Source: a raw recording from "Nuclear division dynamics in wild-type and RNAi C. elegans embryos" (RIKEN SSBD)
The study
A collection of 3D time-lapse DIC recordings of early C. elegans embryos, either wild type (N2) or with one gene silenced by RNAi, made to measure nuclear division dynamics. The listing here holds two let-754 recordings and four wild-type ones.

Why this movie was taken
It is one of the RNAi recordings, an embryo after RNAi of let-754 (C29E4.8). It was not selected for what it shows and may be uneventful. Imaging is label-free DIC, so there is no fluorescent marker and grey levels reflect optical relief. The six panels are six focal planes of the same embryo, 3.5 µm apart, in reading order (top left to bottom right); a nucleus can pass from one panel to the next. Scale 0.158 µm per pixel. Anterior is not marked. There are 180 frames, 40 s apart, from 0 to 119.3 min of recording; time since fertilisation is not recorded. Each frame was shrunk and divided by its median brightness, so overall brightness changes over time cannot be judged. 105 frames are missing from this copy and are black, leaving about 75 usable; events in the gaps are not visible. There is no printed clock.

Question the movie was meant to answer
When and where do nuclei divide in an early embryo after let-754 RNAi, and does this differ from wild type?

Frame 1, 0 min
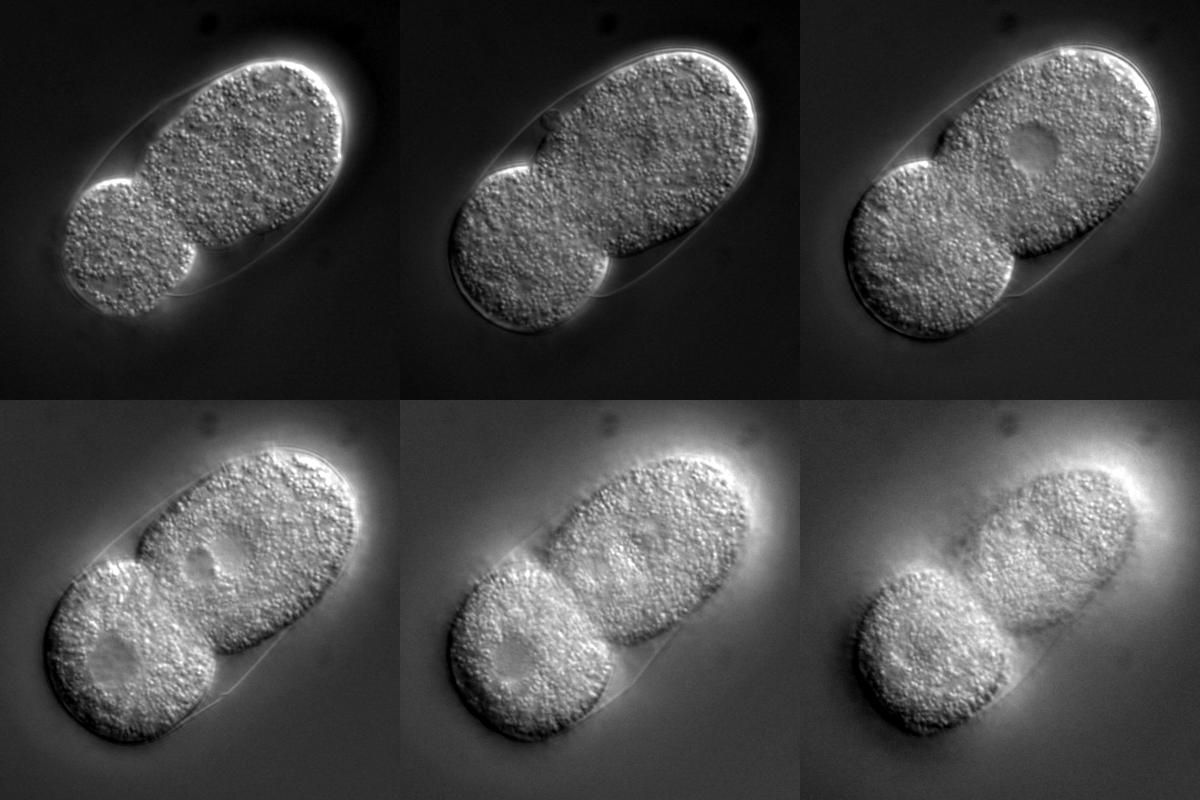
This is a one-cell *C. elegans* zygote inside its eggshell, caught while its cortex polarises and its two pronuclei still lie apart. It is about to divide by rapid cleavage without growth, running mostly on maternal RNA, protein and mitochondria. Normally the zygote's spindle shifts toward the posterior, giving a larger anterior AB cell and a smaller posterior P1; AB then divides about two minutes before P1. let-754 encodes an adenylate kinase, which interconverts ATP, ADP and AMP, so its depletion could strain energy supply. The experiment asks whether that changes when or where nuclei divide.

The deep constriction is most likely the pseudocleavage furrow, made by the actomyosin contraction that accompanies polarisation. It narrows the zygote to about 17 µm, roughly half its width, but granular cytoplasm runs through the neck without a boundary in the second and third planes. A late, incomplete cleavage is less likely but not excluded by one frame. Each lobe holds one smooth, round, yolk-free nucleus about 7 µm across: probably the oocyte pronucleus in the larger, presumably anterior lobe and the sperm pronucleus in the smaller one. The larger lobe also has a sharply bounded clearing about 4 µm across, near the neck and one plane deeper than its nucleus. It could be an extra nucleus, for example from faulty meiosis, or a granule-poor region; later frames may tell.

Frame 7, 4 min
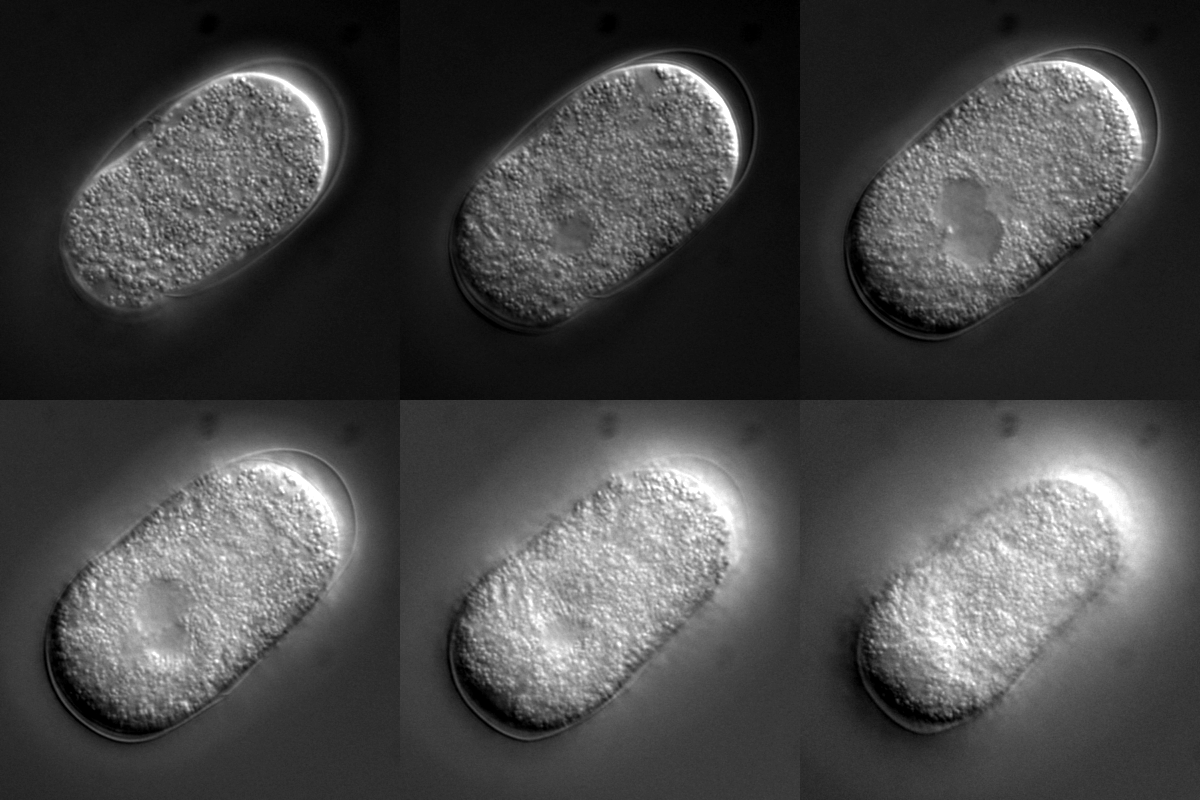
This embryo is a one-cell zygote bringing its maternal and paternal genomes together. The deep constriction has now almost completely relaxed, leaving one continuous granular cytoplasm and a shallow notch, as expected of a pseudocleavage furrow. In wild type, this furrow forms transiently during actomyosin-driven polarization and regresses around pronuclear meeting.

The two pronuclei, previously far apart, now press together behind the embryo's middle, within the former smaller lobe's half. That half is therefore probably posterior: the oocyte pronucleus usually travels farther, carried by dynein along microtubules from the sperm centrosomes. Depletion evidently still permits this migration. The pronuclei lie side by side across the long axis, so the centrosome–pronuclear complex may already be rotating, though centrosomes are not resolved. Their smooth clearings suggest nuclear envelopes remain largely intact. The earlier extra clearing can no longer be followed separately; an additional nucleus within this cluster remains possible.

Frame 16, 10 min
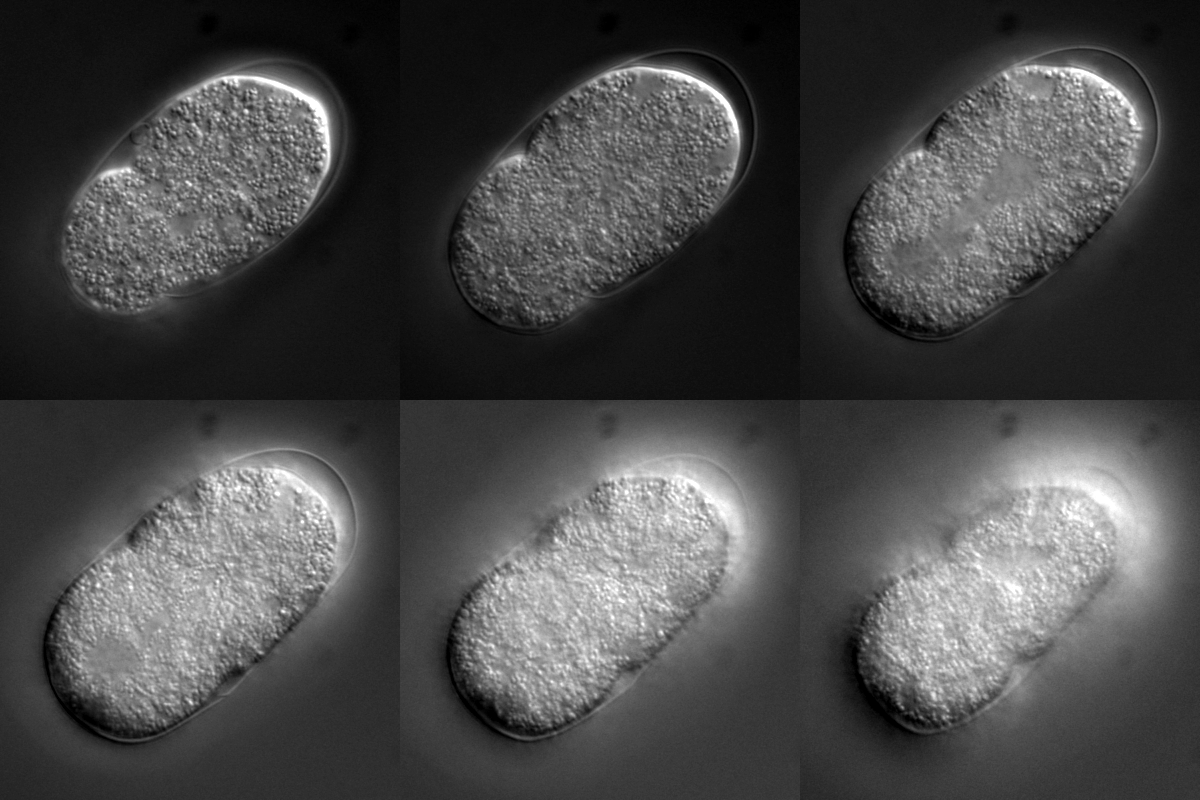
The zygote has gone through its first mitosis and begun cytokinesis. By about 5–6 min, the paired pronuclei lose their crisp outlines and their clearing moves slightly toward the middle, probably as dynein centres and turns the complex and the nuclear envelopes break down. Between 8 and 9 min the clearing becomes drawn out along the long axis. Now two granule-poor zones, most likely the spindle poles with their asters and segregating chromosomes, lie far apart, joined by a narrow clear band typical of late anaphase.

The presumed posterior zone lies much nearer its pole than the anterior zone, as expected when cortical dynein pulls harder on the posterior aster. The cleavage furrow cuts in slightly toward that end and deeper on one side, so a larger AB and smaller P1 should result. The spindle appears bipolar, with no evident third pole, which weakens the extra-nucleus idea. let-754 RNAi has not blocked spindle assembly, elongation or furrowing here; without wild-type timing, a modest delay cannot be excluded.

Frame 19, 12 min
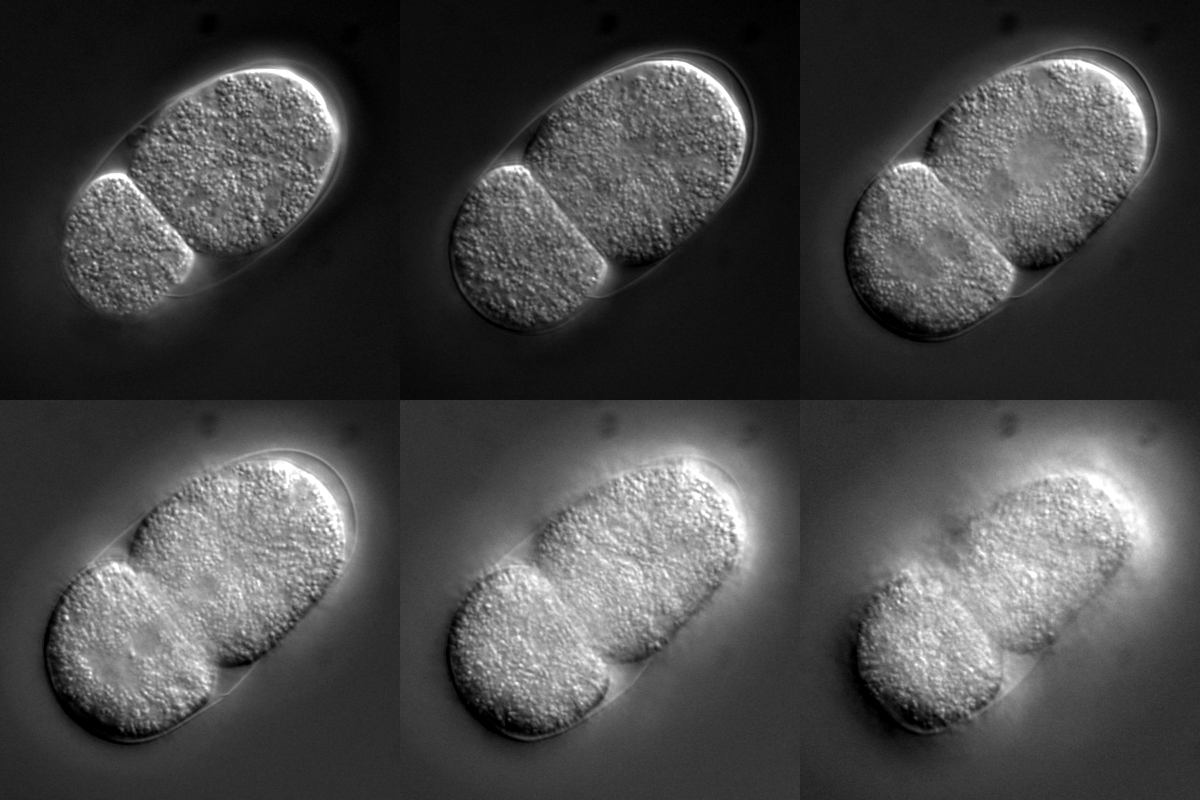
The zygote has nearly completed cytokinesis, producing a larger presumptive anterior AB cell and a smaller posterior P1. The furrow deepens from both sides between 10 and 11 min, and the cells are already partitioned in the shallowest plane before the boundary spans the next deeper planes by 12 min. The contractile ring is therefore probably closing unevenly, as actomyosin draws membrane inward fastest from one side. The boundary is less clear deeper down, so DIC cannot show whether final membrane separation has occurred.

Each daughter has inherited a granule-poor zone, and P1's has moved away from the posterior pole toward the cell centre as spindle pulling ends. Smaller clear patches lie on the boundary side of these zones, where chromosomes sit in telophase. They are probably reforming nuclei beside the centrosomes, but no smooth, round nuclei are resolved yet. Enough energy evidently remains for rapid, asymmetric division, though residual LET-754 or maternal ATP could sustain it.

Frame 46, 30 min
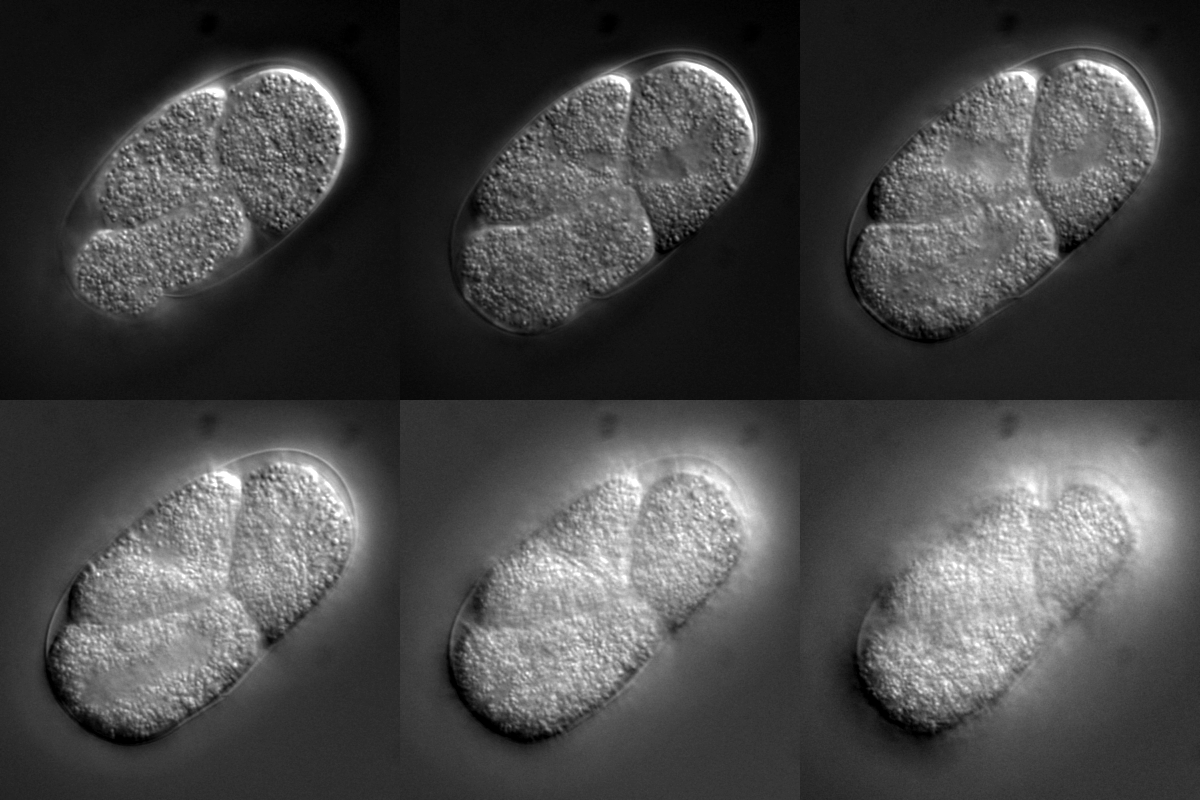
AB has divided ahead of P1, so the embryo has three cells and P1 is in mitosis. By 21 min each cell has a single round nucleus, confirming that the first division's nuclei reformed and weakening the extra-nucleus idea further. P1's nucleus lies toward the posterior. By 27 min AB has lost its nuclear outline and shows a granule-poor, aster-like zone in the shallowest plane, so its spindle is probably tilted through the depth. P1's nucleus is still visible but blurred and closer to the cell centre, probably in prophase.

By 30 min the AB daughters hold clear zones typical of telophase. The posterior-lying one, presumably ABp, has slipped alongside P1 as the tight eggshell forces the cells to skew; its side would become dorsal. P1 has elongated, with separated clear zones along its length, suggesting anaphase. In wild type, PAR polarity also makes AB enter mitosis first, so let-754 RNAi has preserved this order, though the cycle's length needs wild-type comparison.

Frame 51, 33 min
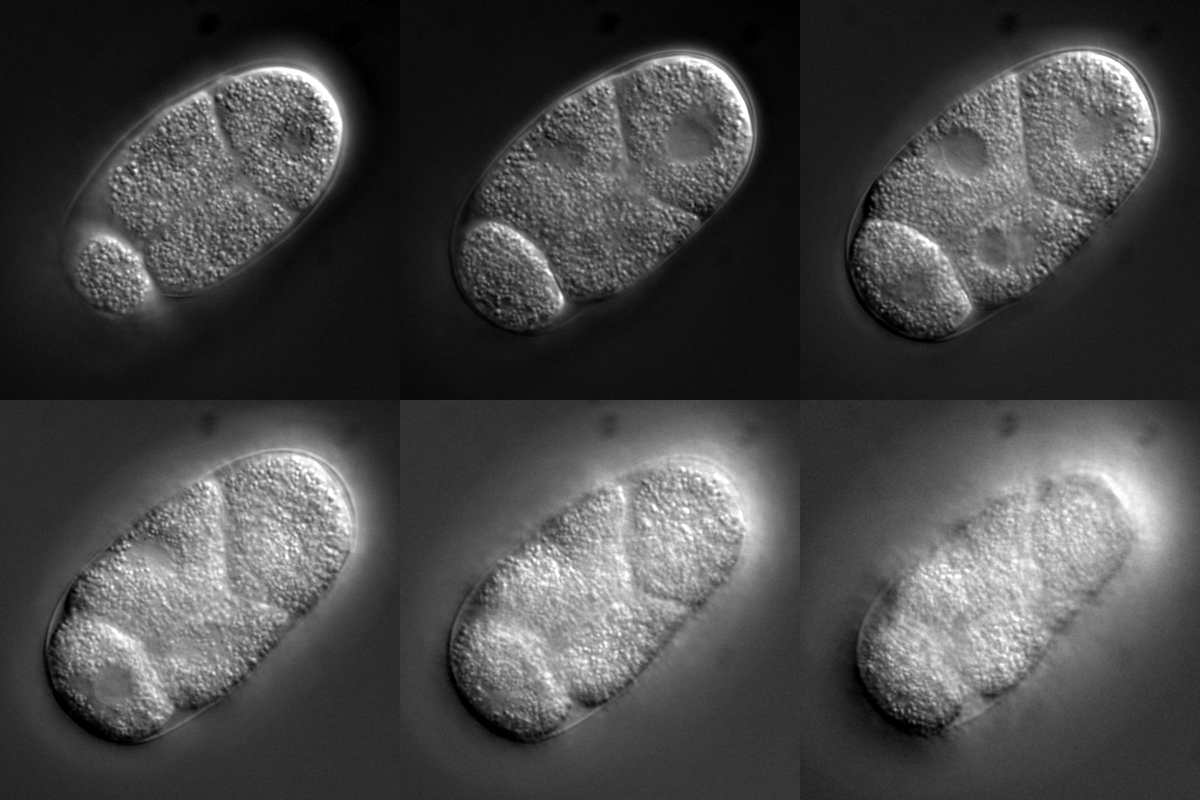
P1 has completed its division, so the embryo now has four cells in the diamond arrangement known from wild type: ABa anterior, ABp dorsal, EMS ventral and a smaller P2 posterior. P1's unequal cleavage was unseen in the gap, but its size difference suggests that PAR-driven spindle displacement still works in this lineage.

Smooth, round nuclei have reformed and swollen in ABa and ABp. EMS has a smaller nucleus and P2 a clear nuclear zone one plane deeper, as expected if P1's daughters left mitosis later. The cells have also flattened against one another, and the deep notch between ABa and ABp has largely closed, probably as mitotic cortical tension falls and adhesion spreads the contacts.

P2 touches both ABp and EMS, the contacts through which, in wild type, it signals by Notch and Wnt. The ABp–EMS boundary is hard to see, probably because the membrane lies obliquely, though incomplete separation cannot be excluded.

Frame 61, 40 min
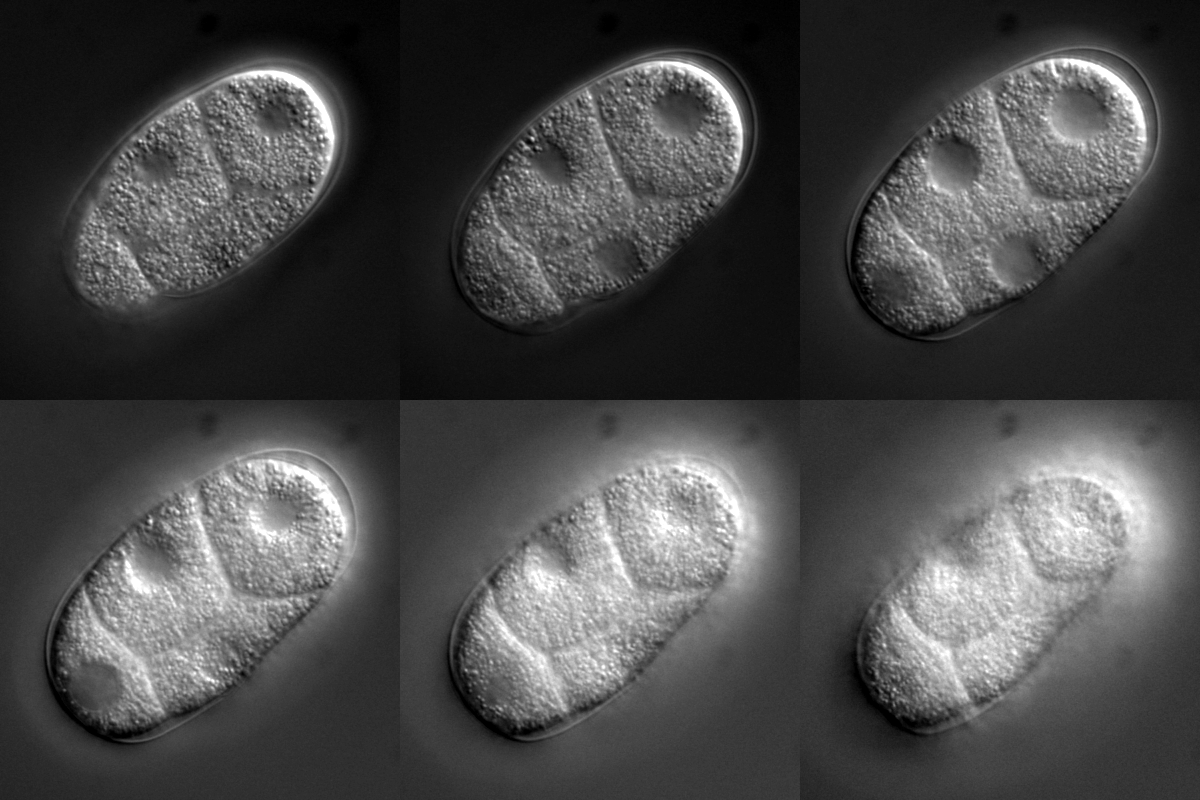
The four cells are passing through interphase, enlarging their nuclei for the next division. EMS's nucleus grows most clearly, becoming smooth and round by 38 min, then shifting toward its outer, ventral side by 40 min. Nuclear import probably drives the swelling while DNA replicates, and microtubules or cell reshaping may move the nucleus. ABa, ABp and P2 also keep clear nuclei, so none has visibly entered mitosis about 10 min after AB's division. Similar intervals occur in wild type, so this alone shows no let-754 delay.

The cells also change shape. ABa rounds away from the anterior eggshell and bulges into EMS, while P2 flattens more broadly against ABp and EMS. Cortical tension and adhesion are probably rebalancing, although slight embryo movement could contribute to the anterior gap. The ABp–EMS boundary now appears in the two deepest planes, weakening my earlier concern about incomplete separation. P2's nucleus still lies posteriorly, and no spindle orientation is visible in P2 or EMS.

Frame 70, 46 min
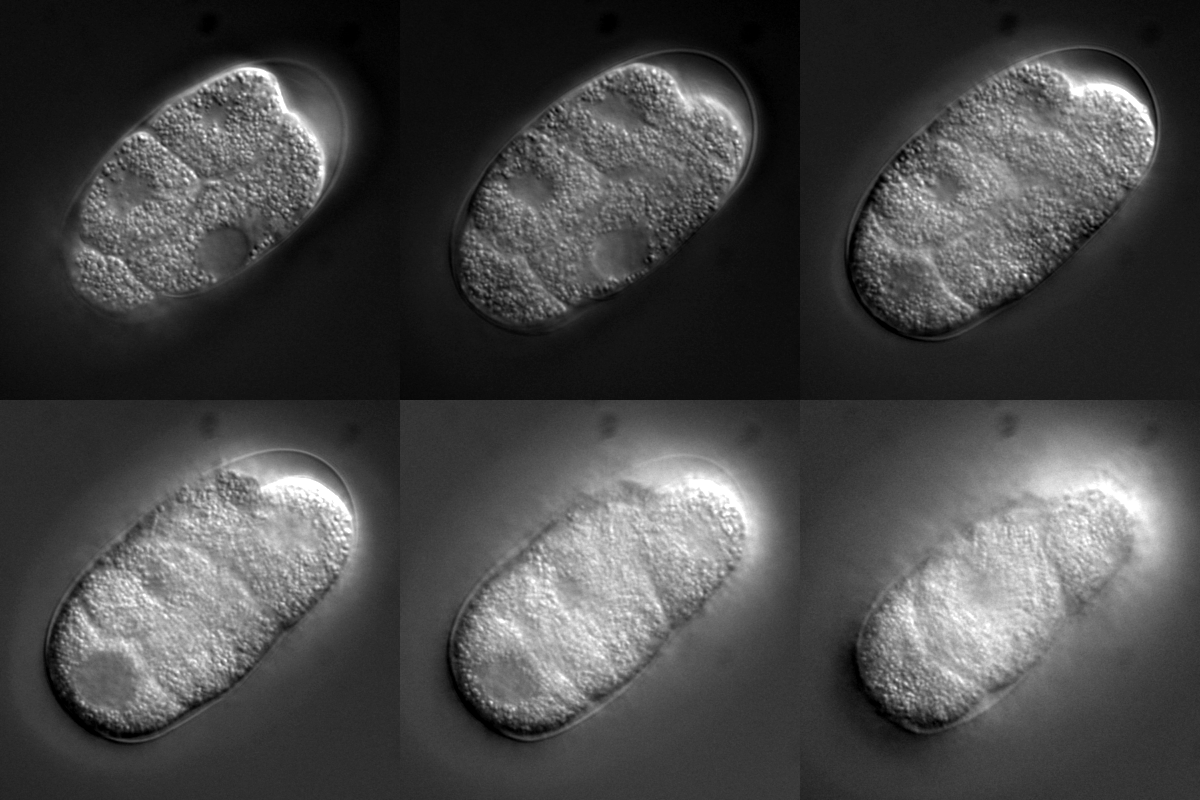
ABa and ABp have gone through mitosis while EMS and P2 remain before nuclear breakdown, so the AB lineage still leads the cell cycle. Both AB cells keep round nuclei at 41 min. By 46 min these have given way to irregular granule-poor zones, typical of spindle poles or reforming nuclei. A deep notch splits ABa's anterior surface, probably its cleavage furrow, with one daughter lying shallower and the other deeper. This tilt suggests a left–right division skewed along the body axis, as in wild type. ABp's second daughter is poorly resolved, so its furrowing is less certain.

EMS's nucleus stays smooth, swells and moves to shallower planes, probably because the dividing AB cells push EMS aside. P2's nucleus also enlarges and sits more centrally. Their later timing fits slower cell-cycle entry. The ABa furrow comes about 35–36 min after the zygote's, and AB's own division fell about halfway between. In four wild-type recordings of this set the same two AB-lineage cycles take about 27–30 min. This embryo is therefore cycling roughly a quarter slower, without arrest. let-754 depletion could do this by limiting ATP, but so could a cooler stage or ordinary variation between embryos.

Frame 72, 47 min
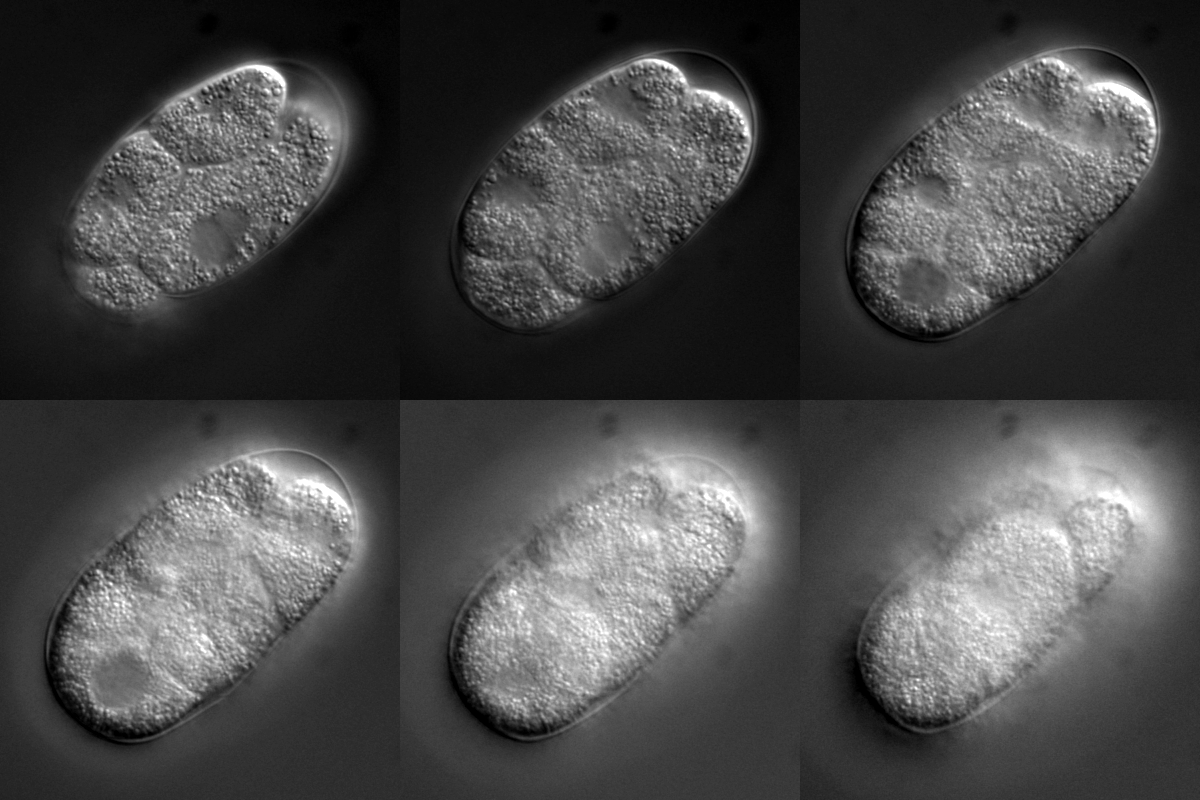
EMS is now entering mitosis, following the AB cells, while P2 still waits. The smooth, sharply bounded EMS nucleus of 46 min has become a larger, irregular clear zone with blurred edges, most likely because its envelope is breaking down as a spindle forms. The zone is drawn out roughly along the embryo's long axis. In wild type, signals from P2 orient the EMS spindle this way, but no poles or chromosomes are resolved here, so orientation remains a guess.

The ABa cleavage furrow has deepened, and clear patches flank it in the third plane, probably the daughters' reforming nuclei. ABp also has a small, rounder clear patch there, consistent with mitotic exit, although its division plane remains unclear. P2 keeps a distinct round nucleus, now clearest in shallower planes, probably as neighbours rearrange or focus shifts slightly. let-754 RNAi has therefore preserved the AB–EMS–P2 order of mitotic entry so far.

